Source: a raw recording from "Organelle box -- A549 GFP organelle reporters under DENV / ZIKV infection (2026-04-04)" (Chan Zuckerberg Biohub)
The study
Live human lung adenocarcinoma A549 cells, each well carrying one GFP-tagged organelle marker (seven markers in all), were imaged in 3D every 6 h on a spinning-disk confocal, either uninfected or infected with dengue or Zika virus. With this marker there is one well per condition.

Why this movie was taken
It is one of 8 fields from the dengue well (A2) of the LAMP1 line; 9 uninfected fields (A1) and 8 Zika fields (A3) share its layout and fixed contrast. The collection allows organelles and cell shape to be compared across conditions; this field was not chosen for what it shows. Left: GFP-LAMP1, a lysosome marker, as a maximum projection that may not span the full cell depth, reduced in size, gamma 0.7, brightest parts may saturate. Right: the same field in label-free phase, one plane, reconstructed from brightfield. 0.352 µm per pixel. Five frames, at 0, 6, 12, 18 and 24 h after the first; filming began a few hours after virus was added, dose not given. No channel shows which cells are infected. Cells can move, divide or detach unseen between frames. Bleaching, drift and focus are uncorrected.

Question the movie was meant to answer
Over 24 h in the dengue-infected well, do the LAMP1 signal and the cells' number, shape and texture change or stay the same, and does any change differ from the uninfected and Zika wells?

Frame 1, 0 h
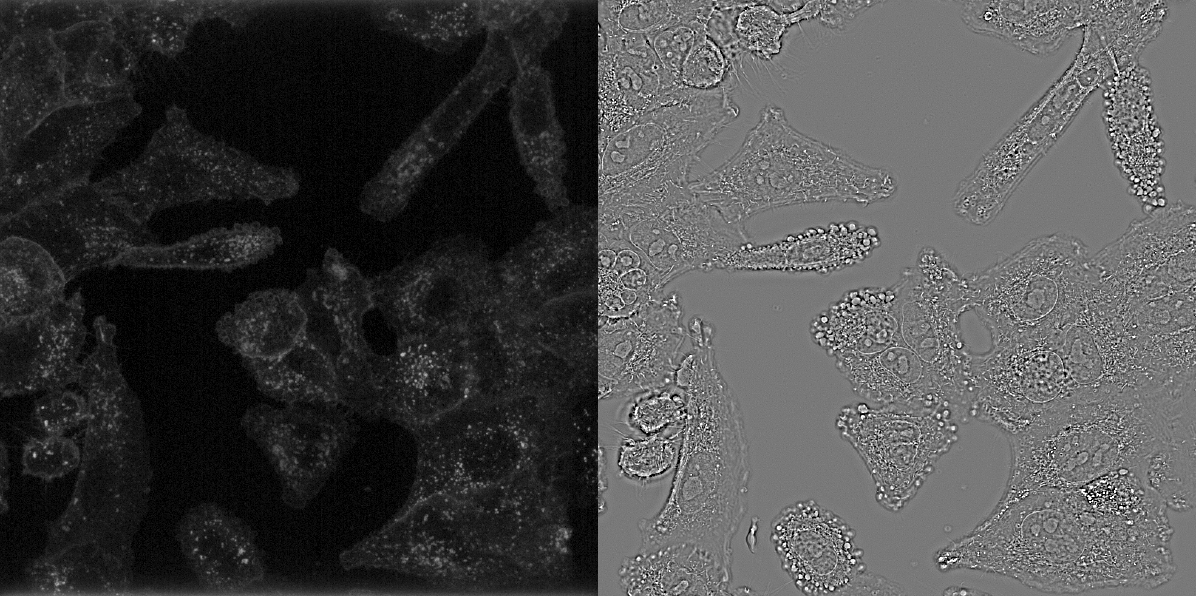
These A549 cells, an epithelial line from lung adenocarcinoma, carry GFP on LAMP1, a membrane glycoprotein of late endosomes and lysosomes. Those acidic compartments digest endocytic and autophagic cargo, travel along microtubules and can fuse with the plasma membrane. From other work, dengue enters by endocytosis, fuses from acidified late endosomes and replicates on ER membranes, so infection could alter lysosome number, size or position, and eventually cell survival. The series tests for that over 24 h.

At this first time point most cells are spread and attached, in islands separated by bare substrate, with intact nuclei and nucleoli. Their lysosomes are discrete puncta, scattered in some cells and gathered beside the nucleus in others; one cell in the central island holds a dense cluster of larger, brighter ones. Faint LAMP1 at cell borders probably reflects the fraction at the plasma membrane.

Several cells, including the narrow one, the isolated oval one and the triangular one, are already studded with round beads. In the narrow cell LAMP1 outlines a scalloped edge, which favours membrane blebs. A few cells are rounded, either dividing or loosely attached. Blebbing this early could be handling stress, intrinsic variation or infection; without an infection marker, this frame cannot tell.

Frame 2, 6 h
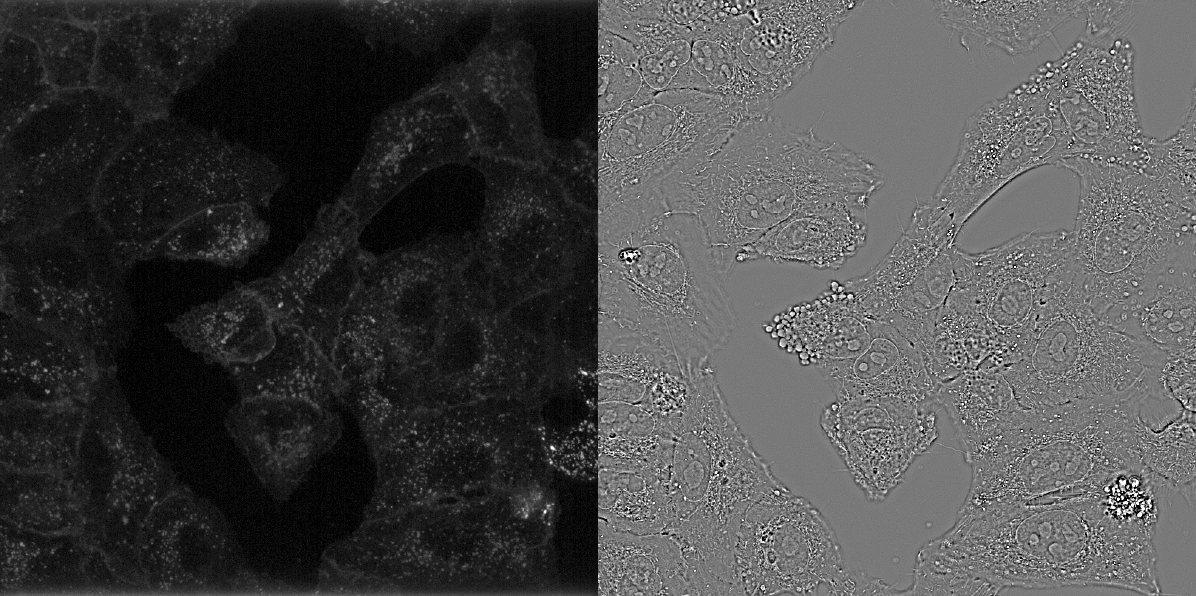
The A549 cells have mostly spread and reconnected rather than deteriorated. They cover about 85% of the field, up from 77%, and the central island now joins the upper cells through an elongated cell bridging a remaining gap. This fits actin-driven protrusion and new cell-cell adhesion, with some division: two flat, side-by-side nuclei lie near where two rounded cells sat at 0 h, consistent with daughters respreading.

Blebbing has eased in places: the small triangular cell has lost most of its beads, and a shorter, flatter cell, probably the former narrow one, keeps only small ones at its free end. The cell at the island's left tip remains heavily beaded, and the bridged upper cells have beads along their margins. Reversal suggests much of the early blebbing was transient cortical stress rather than committed death, but does not rule out infection.

LAMP1 remains in discrete puncta, with no field-wide rise or collapse. The bright cluster in the central island is less conspicuous, through dispersal, movement or focus. At the right edge, very bright lysosomes fill two cell bodies joined by a narrow neck, probably sisters finishing division; an overlapping field shows a single such cell there at 0 h. Just below, a separate compact beaded body with its own hazy LAMP1 patch is probably a dying cell or remnant; a similar granular patch was already there. Neither gives a dengue-specific sign.

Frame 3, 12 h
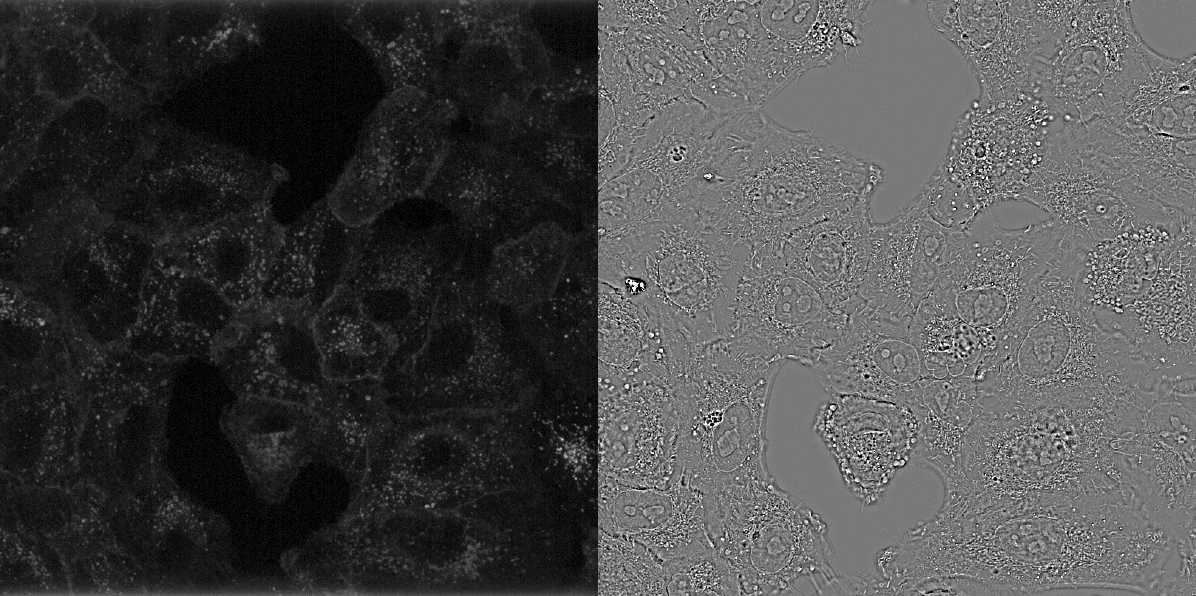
The A549 sheet keeps closing: cells from the left and the central island now meet across the cleft that separated them, leaving smaller gaps above and around the triangular cell. Spreading and migration probably account for most of this, though divisions also add cells.

Blebbing has moved between cells rather than accumulating. The heavily beaded cell at the island's tip is gone as such; flat, nearly smooth cells with bright lysosomes occupy that area, so it probably respread. The triangular cell has a beaded margin again, and the bridge region and right side now hold strongly beaded cells. Continued onset weakens handling stress as the sole explanation; intrinsic cortical instability or infection remain possible.

LAMP1 is still punctate in most cells. A flat, nucleated cell at the lower right holds the field's brightest lysosome cluster, gathered beside its nucleus; it lies where the lower of the two lysosome-bright cells was at 6 h and is probably that cell after respreading. The triangular cell keeps its hazy juxtanuclear signal, and the beaded bridge cell shows a visible outline with few bright puncta, although its greater height may put lysosomes outside the projection. The compact beaded body nearby is no longer there, probably detached or displaced. Widespread cell loss is not evident.

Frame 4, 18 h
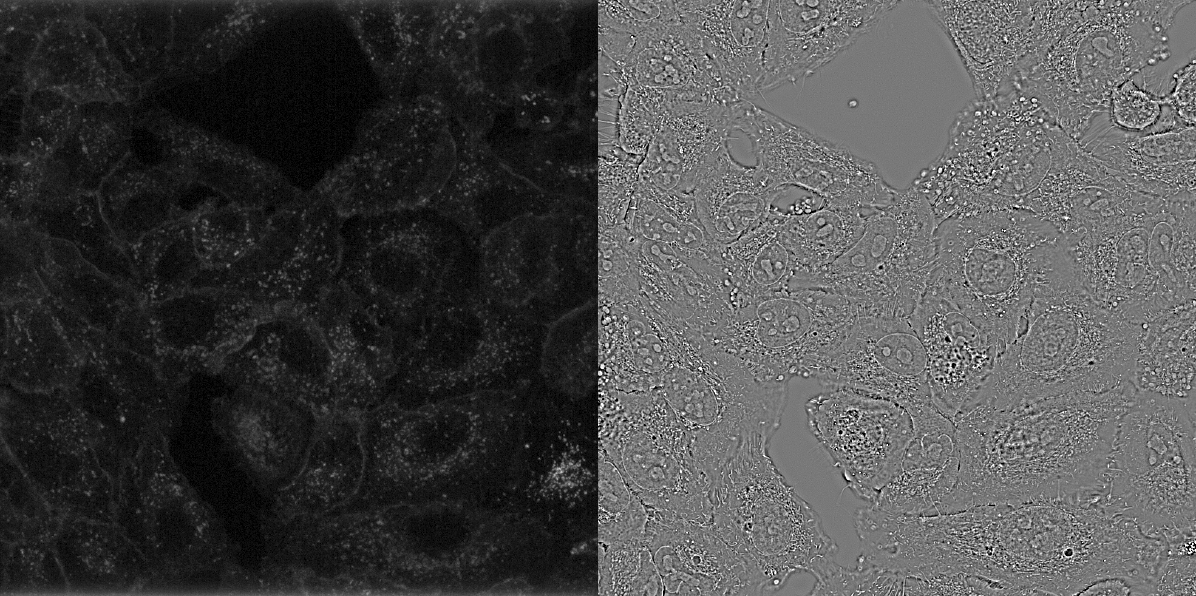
The A549 cells continue to flatten and close the sheet: a nucleated cell now fills the bay beside the formerly triangular cell, and the lower gap narrows to a cleft. Blebbing still reverses in some cells. The bridge cell is broader, with a visible nucleus but beads persisting along one side, and a flat cell with a clear nucleus and a similar LAMP1 outline occupies the site of the strongly beaded right-hand cell. Cortical tension and membrane attachment are probably recovering there, which argues against blebbing as a one-way dengue effect. Other cells at the right and left edges remain beaded, so recovery is not general. At the upper right, two newly rounded cells of similar size are joined by a thin strand, so they are probably sisters late in division, though detachment is possible.

The formerly triangular cell has a smoother margin but a granular interior obscuring its nucleus. Its hazy LAMP1 does not show that these granules are lysosomes; vacuoles or lipid droplets are possible.

Lysosomes elsewhere remain punctate, often ringing the nucleus. The lower-right cell keeps its dense, bright cluster beside the nucleus while staying flat and attached, so an unusually large LAMP1 load is compatible with survival here.

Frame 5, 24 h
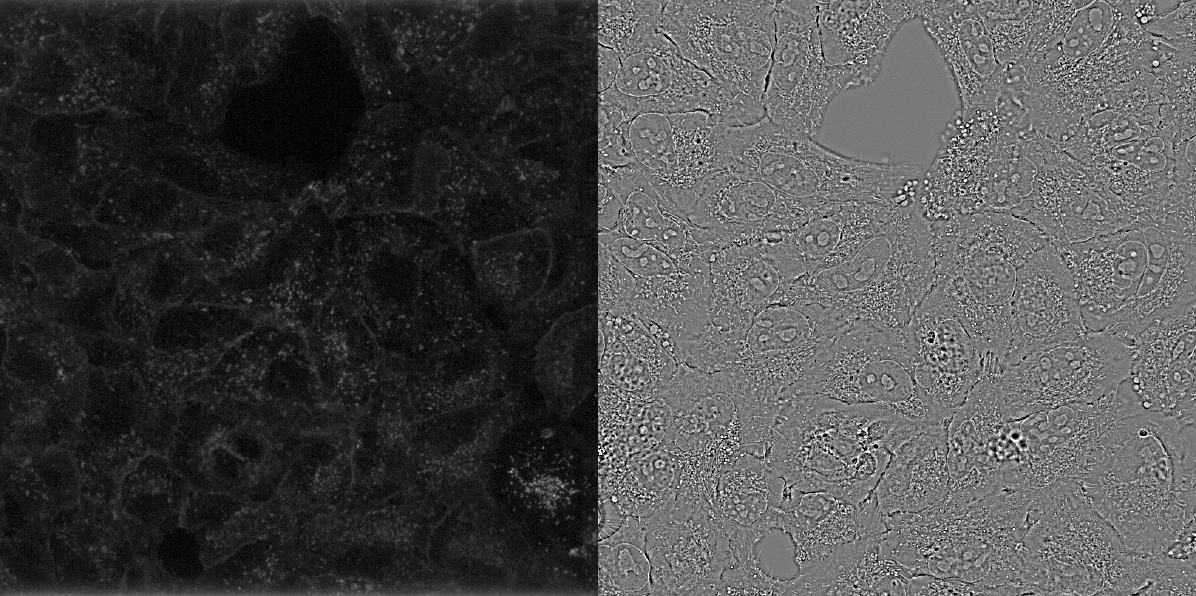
The A549 sheet is nearly confluent, covering about 97% of the field: cells have advanced from both sides of the lower cleft, leaving a small hole, and the upper gap has shrunk. Nucleated cells fill the closed area, so migration and spreading, with probable divisions, still outpace any loss. Flat cells, including two close-set nuclei, occupy the site of the two rounded cells, consistent with division, though detachment and replacement remain possible.

The bridge cell still carries dense beads beside the gap, and a few cells at both edges keep some. The formerly triangular cell is now enclosed by neighbours; its hazy LAMP1 lies around and in a line between two dark, outlined areas, probably two nuclei. Coarse round inclusions persist in one central cell and appear near another, possibly vacuoles or lipid droplets.

LAMP1 puncta are fainter, ending a gradual fall of about a quarter in punctate contrast since 0 h, whereas the diffuse cell signal fell only about a tenth. Uniform bleaching alone fits this poorly; focus, changing cell height or real lysosome change could contribute. The lower-right cell keeps its bright cluster. Over 24 h this field shows growing coverage and patchy, partly reversible blebbing, without widespread death or lysosomal collapse. Uninfected fields also fill in, contain beaded cells and can lose punctate contrast (4% and 22% in two fields), so none of this is attributable to dengue.

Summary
A549 cells balance cortical tension, adhesion and spreading, while LAMP1-bearing late endosomes and lysosomes digest cargo. Dengue fuses mainly from late endosomes [PMC2592694], so infection might disturb this system.

At 0 h the cells formed islands separated by bare substrate, and several bore beads that are probably membrane blebs. By 6 h they had spread and bridged gaps, and some blebbing had eased. At 12 h the left and central groups met, while blebbing appeared in other cells. At 18 h flat, nucleated cells occupied several formerly beaded sites, suggesting recovery, although replacement between frames is possible. By 24 h the sheet was nearly confluent, with two main gaps. Spreading and migration, with probable divisions (paired cells at 6 and 18 h), therefore outpaced any loss.

Lysosomes stayed mostly punctate throughout, scattered or around nuclei. Their punctate contrast fell gradually by about a quarter, more than the diffuse signal did, for reasons that may include focus, cell height or lysosome change. Neither widespread death nor lysosomal collapse appeared.

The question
This movie, with two uninfected and two Zika fields beside it, answers the question partly. Within this dengue field, coverage rose from about 77% to 97% between 0 and 24 h, and visible nuclei from roughly 30 to 50 by eye. Cells became flatter and more tightly packed. Blebbing was patchy and often reversible, but persisted beside the upper gap and in some edge cells at 24 h. The uninfected fields closed at least as fully (69% and 82% to about 100%) and the Zika fields reached 95% or more; all also contained beaded cells. So growth and blebbing show no clear dengue effect. LAMP1 kept its punctate pattern in every field. Punctate contrast fell 28% here, 4% and 22% in the uninfected fields, and changed by -1% and +12% in the Zika fields. The dengue fall is the largest, but close to one control; a second dengue field with a similar fall largely overlaps this one, so it is not independent. Infected cells are unmarked, and one well per condition cannot separate virus from well effects.

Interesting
1. A flat cell at the lower right holds an unusually bright LAMP1 cluster at 12, 18 and 24 h. At 6 h two lysosome-bright cells joined by a narrow neck lie there, and an overlapping field shows one such cell at 0 h, so both sisters probably inherited the load at division. Similar bright cells occur in uninfected and Zika fields, so the trait is not dengue-specific. High reporter expression or lysosome accumulation could cause it. Endogenous LAMP1 staining, LysoTracker and dengue NS3 staining would separate these.

2. A central cell repeatedly contains coarse round inclusions, with LAMP1 puncta in the same area. They could be enlarged lysosomes, vacuoles, lipid droplets or the multilamellar bodies known from long-cultured A549 cells [PMC5085087]. Persistence in one cell is likely but uncertain at 6 h intervals. Faster 3D imaging with lipid dye and an endocytic tracer would test identity.

3. The formerly triangular cell has hazier LAMP1 than its neighbours from 6 h. Two nucleus-like outlines are visible from the start and again as dark areas at 24 h, with LAMP1 in a line between them, so it may be binucleate. Crowded small lysosomes, reporter retained in the secretory pathway, or cell height could cause the haze. My confidence is moderate for two nuclei and low for the haze. DNA, Golgi and ER markers with full-depth stacks would distinguish these.

